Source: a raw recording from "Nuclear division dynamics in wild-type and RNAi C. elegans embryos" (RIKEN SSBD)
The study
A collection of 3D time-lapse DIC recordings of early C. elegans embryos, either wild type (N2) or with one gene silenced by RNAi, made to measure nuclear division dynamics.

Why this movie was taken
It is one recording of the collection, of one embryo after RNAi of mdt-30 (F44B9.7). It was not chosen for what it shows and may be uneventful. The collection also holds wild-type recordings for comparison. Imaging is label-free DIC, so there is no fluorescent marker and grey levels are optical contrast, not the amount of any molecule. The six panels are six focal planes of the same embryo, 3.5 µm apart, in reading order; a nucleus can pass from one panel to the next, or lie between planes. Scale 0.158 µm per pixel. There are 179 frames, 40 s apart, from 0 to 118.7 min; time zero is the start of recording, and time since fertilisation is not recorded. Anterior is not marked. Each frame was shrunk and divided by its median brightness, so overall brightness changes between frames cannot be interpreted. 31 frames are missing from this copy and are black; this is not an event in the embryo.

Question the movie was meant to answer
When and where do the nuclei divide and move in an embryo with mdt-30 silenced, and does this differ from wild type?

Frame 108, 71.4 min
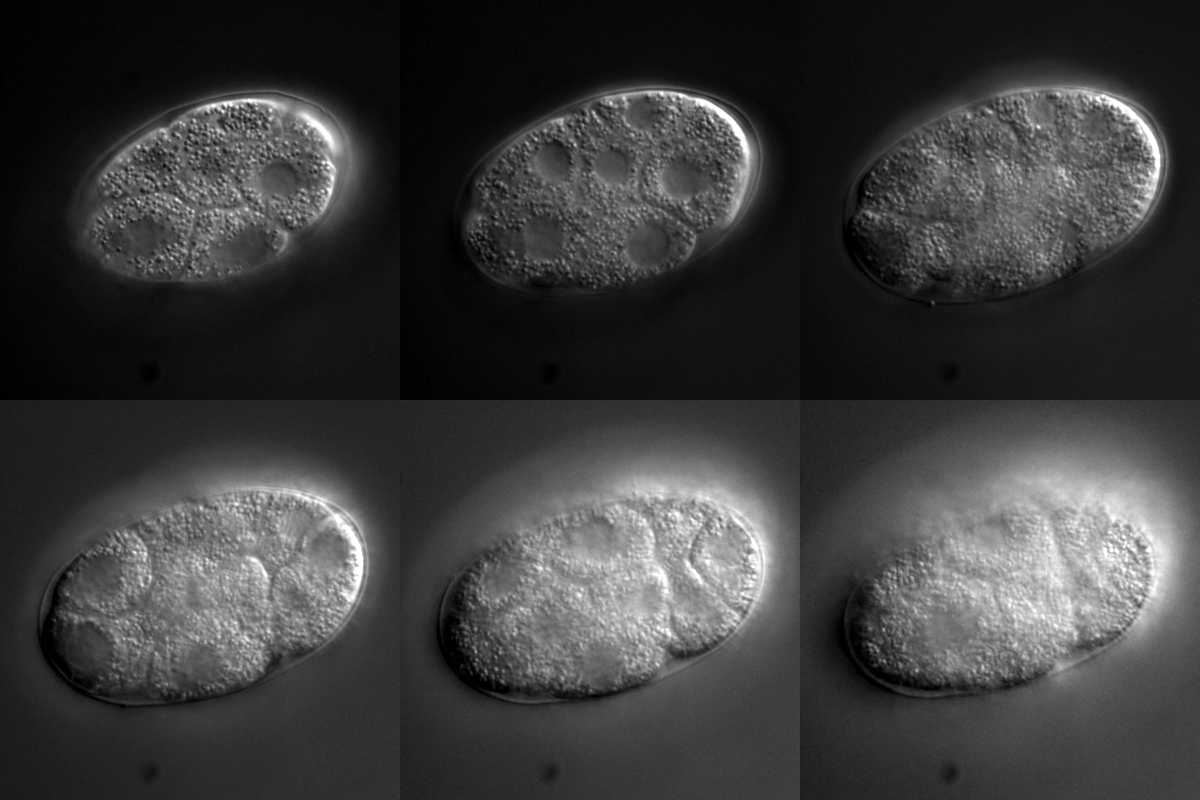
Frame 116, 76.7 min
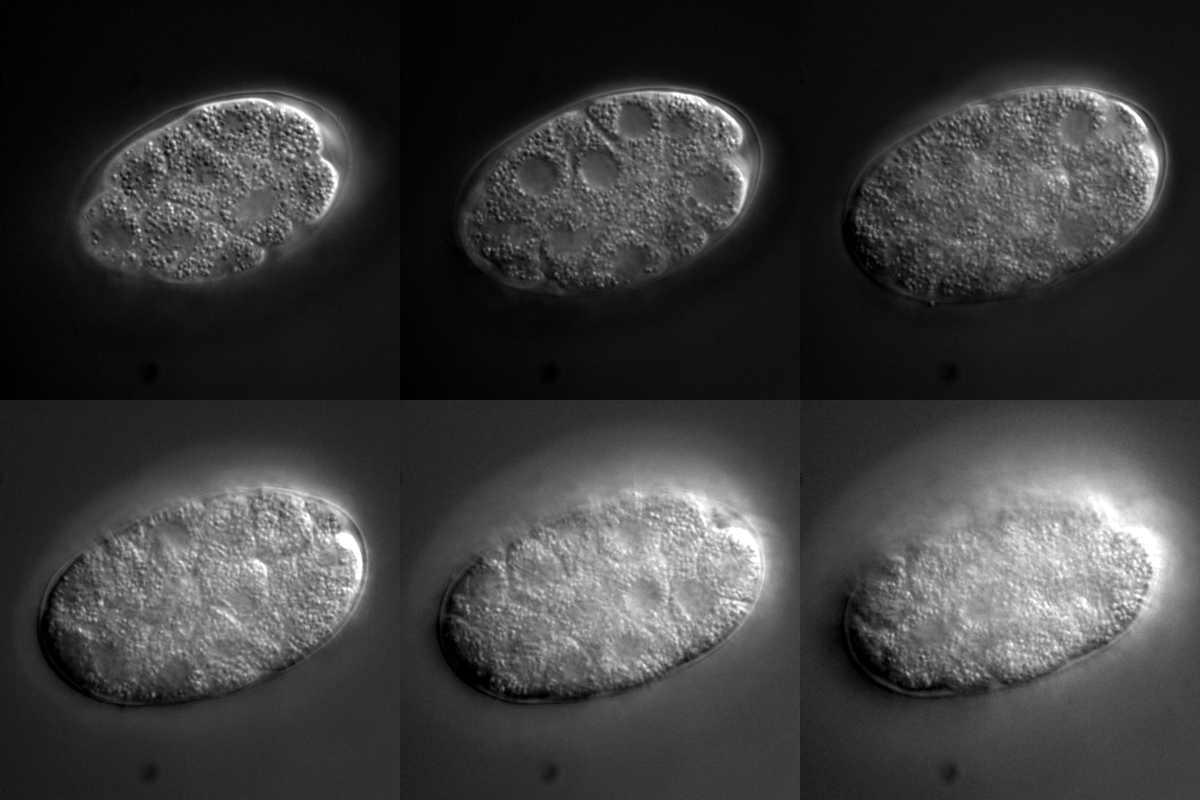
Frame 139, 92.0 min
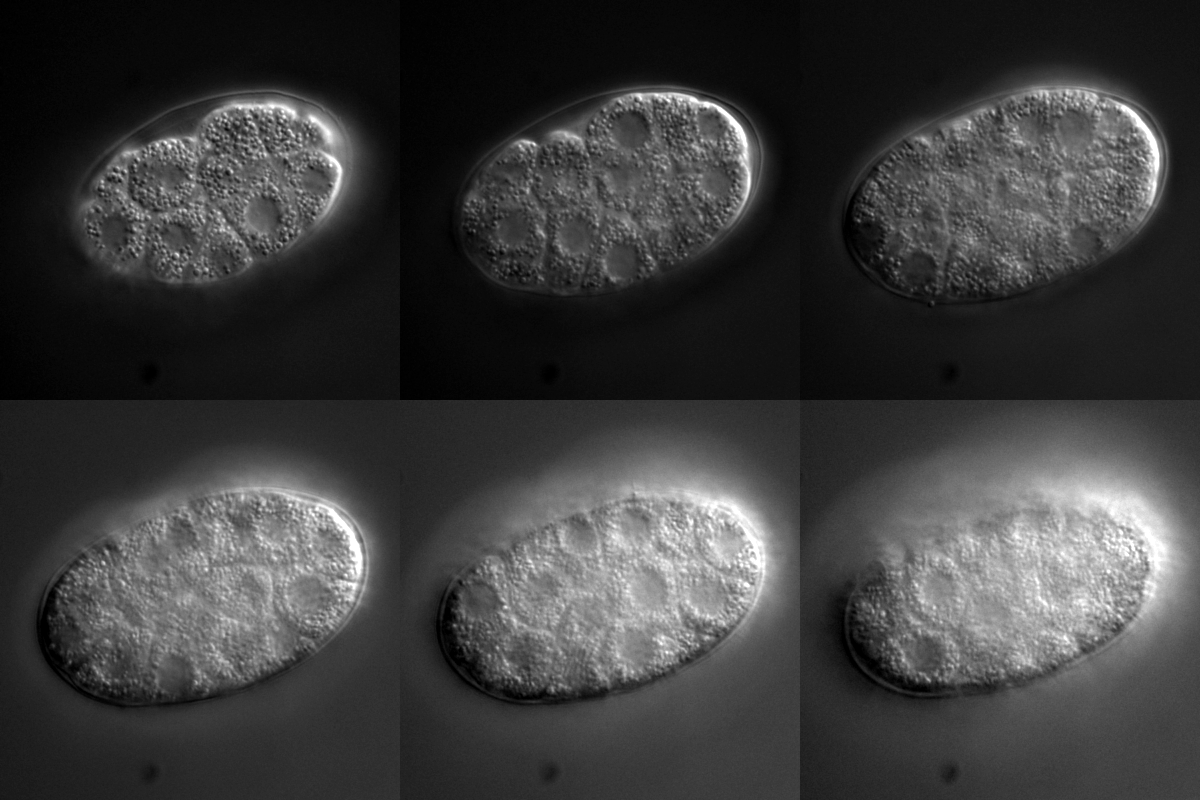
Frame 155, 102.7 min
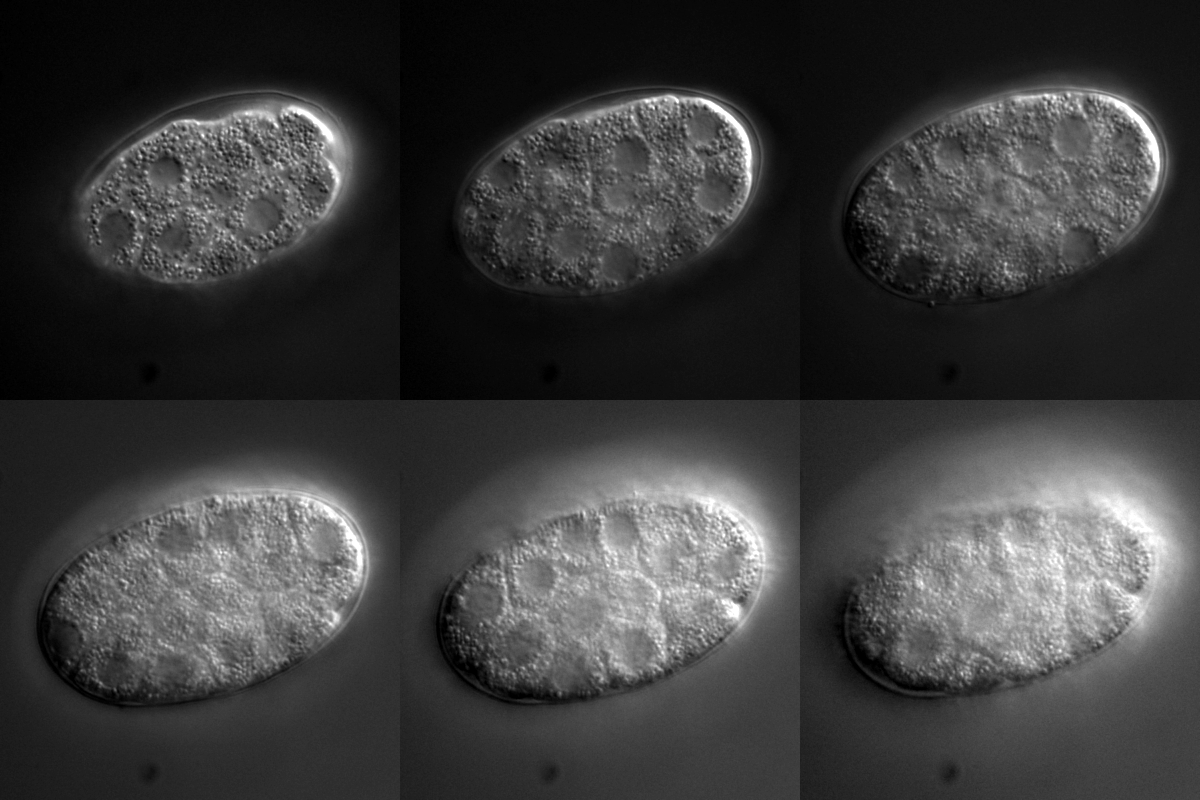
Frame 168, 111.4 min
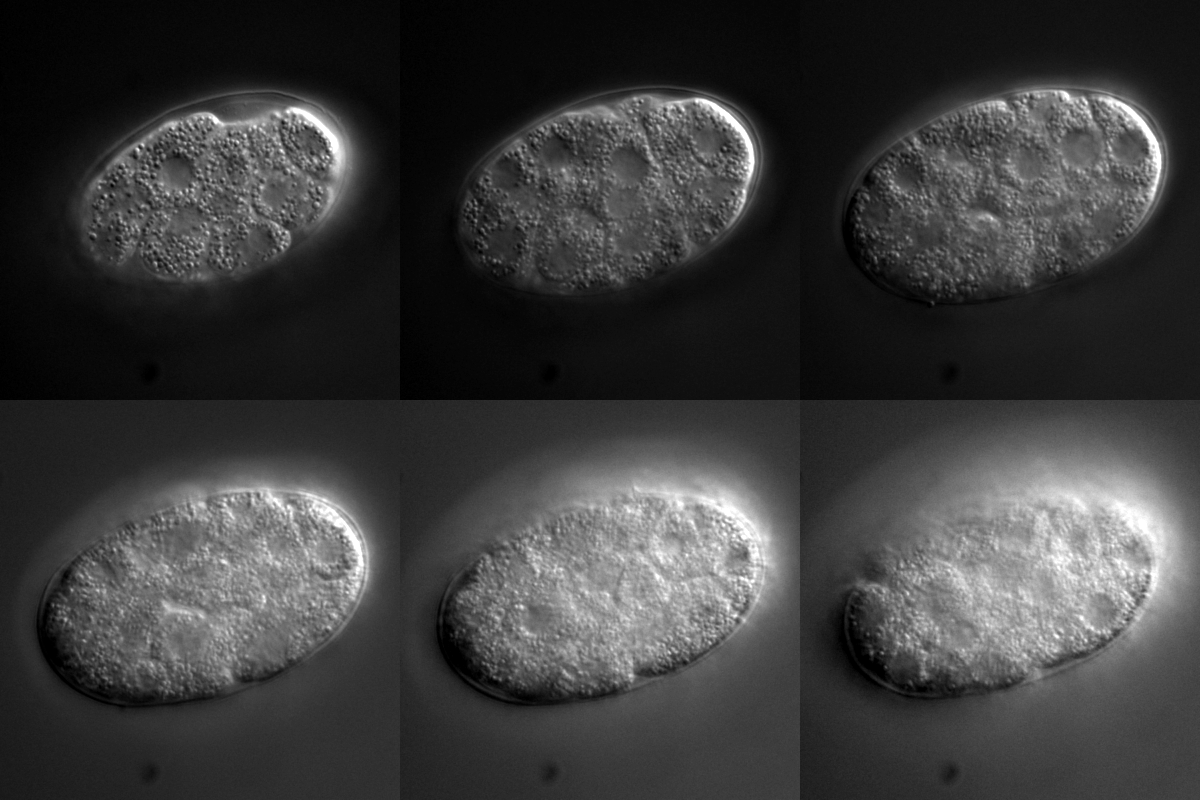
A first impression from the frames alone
The AB cycle from about 16 to 32 cells lengthens abruptly to about 36 min. AB cleavages at about 75 and 111 min are 36 min apart, after intervals of 16.0, 16.3, 17.7 and 20.0 min. Round, sharp AB nuclei stay in view for most of this gap, so a hidden extra division is unlikely. Notes give 23-25 min in three wild-type recordings and only 27-31 min after scaling for this embryo's slow pace. The extra delay fits a maternal-to-zygotic step that needs Mediator (inference). Cooling, light damage, a checkpoint or general ill health could do the same.

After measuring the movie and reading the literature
One slow embryo delays its 16-to-32 AB-cell division
In one worm embryo with the gene mdt-30 silenced, anterior (AB) cells took about 35 minutes between two divisions that are about 24-25 minutes apart in three wild-type recordings; the embryo's general slowness explains about half or more of the difference, and one embryo cannot show that the gene causes the rest.

First, what is missing. The claim that mdt-30 loss delays this division needs repeat embryos, controls filmed alongside with a known temperature, and a measure of silencing. None exists here. One wild type is as slow early on, but ends before the division in question.

What is seen: in the one mdt-30 embryo, AB divisions at about 21, 37.5, 55, 75 and 111 min give intervals of 16.2, 17.8, 20.0 and 35.5 min. I followed four daughters of two lower cells; their nuclei persist to about 107 min and are lost by about 111. The remaining AB cells were not followed; a whole-embryo image-change signal shows no comparable wave between 79 and 107 min.

Three wild types that reach this stage give about 24.4 min by hand (frames). Lengthening here is therefore normal, and the 1.2x slowness of this embryo predicts 29 min. Hand readings leave about 6 min unexplained, and the cycle's share of earlier time, 0.657 against 0.517-0.555, lies outside the wild types.

Results against: the automatic estimate depends on its window. Narrow windows leave 4-5 min, a fixed one about 3, and the widest about none, although it blends neighbouring divisions. A peak finder gave 30 min in one wild type. Imposing this movie's black frames on that wild type moved it from 27.4 to 29.8 min. Missing frames and plane spacing thus blur the size of the effect but cannot produce a 35 min interval, since the longest late gap is 2.7 min.

Cause is untested. Slowness is present from the two-cell stage, and a wild type, filmed on another day judging by its file name, shares it. Late cooling, light damage or poor health would fit. A presumed MS2 cycle shows only the general slowing, but that identity is by position.

The nearest paper opened, PMC4501849, reports that cbp-1 RNAi slows all lineages except E. PMC4309120 shows that wild-type AB cycles lengthen as cells shrink. What would be new is only a link to mdt-30 at one cycle, which I put at 15%. The source record reports no result, and its paper could not be found.

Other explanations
1) mdt-30 loss impairs zygotic transcription and lengthens this cycle (about 15%). For: plausible stage; cbp-1 RNAi slows all lineages but E (PMC4501849). Against: one embryo, unknown silencing, excess 0-6 min, general slowness already present. Early E division and failed gastrulation were not readable.
2) Uniform slowness with no real excess (about 25%). For: widest window leaves about 0 min. Against: that window mixes waves; narrow windows, hand readings and ratios all leave 4-6 min.
3) Hidden division: rejected for the 4 followed daughters; unlikely elsewhere.
4) Missing frames or processing: cannot create it. Longest gap in f110-179 is 2.7 min; main's black frames imposed on wild type give 29.8, 24.9, 24.9 against main 34.8, so the gaps can add about 2.4 min to an automatic reading. Brightness division does not change time; six planes 3.5 µm apart can hide a nucleus between planes.
5) Checkpoint: untested.

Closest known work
Nearest: PMC4501849 (opened, passages). cbp-1 RNAi: E-lineage acceleration, otherwise ubiquitous deceleration, more variable cycle lengths; cdk-8, linked to Mediator, affects sister asynchrony. Same: losing a transcription co-regulator slows embryonic cycles. Differs: genes, lineaging, scale. Left as new: only an mdt-30 link at one AB cycle, untested.
PMC4309120 (opened, passages): wild-type AB cycles lengthen as cells shrink, in intermitotic time, which covers the normal part.
PMC4991786 (opened, passages): ama-1 and sig-7 RNAi disrupt zygotic transcription and gastrulation; no AB timing in the passages returned.
PMC5464003 (not opened; abstract): Mediator subunit 28, a different gene.

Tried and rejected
Peak intervals alone (30 min in 030304_02). Centroids alone (window-dependent). Missing frames as cause. Hidden division. MS4, E2 and C2 as late clocks: not readable or identities unsure. Slow wild type 070111_03: ends too early. Literature for mdt-30 or Mediator embryonic timing: searches 16, 17, 31, 33 found no report for this gene.

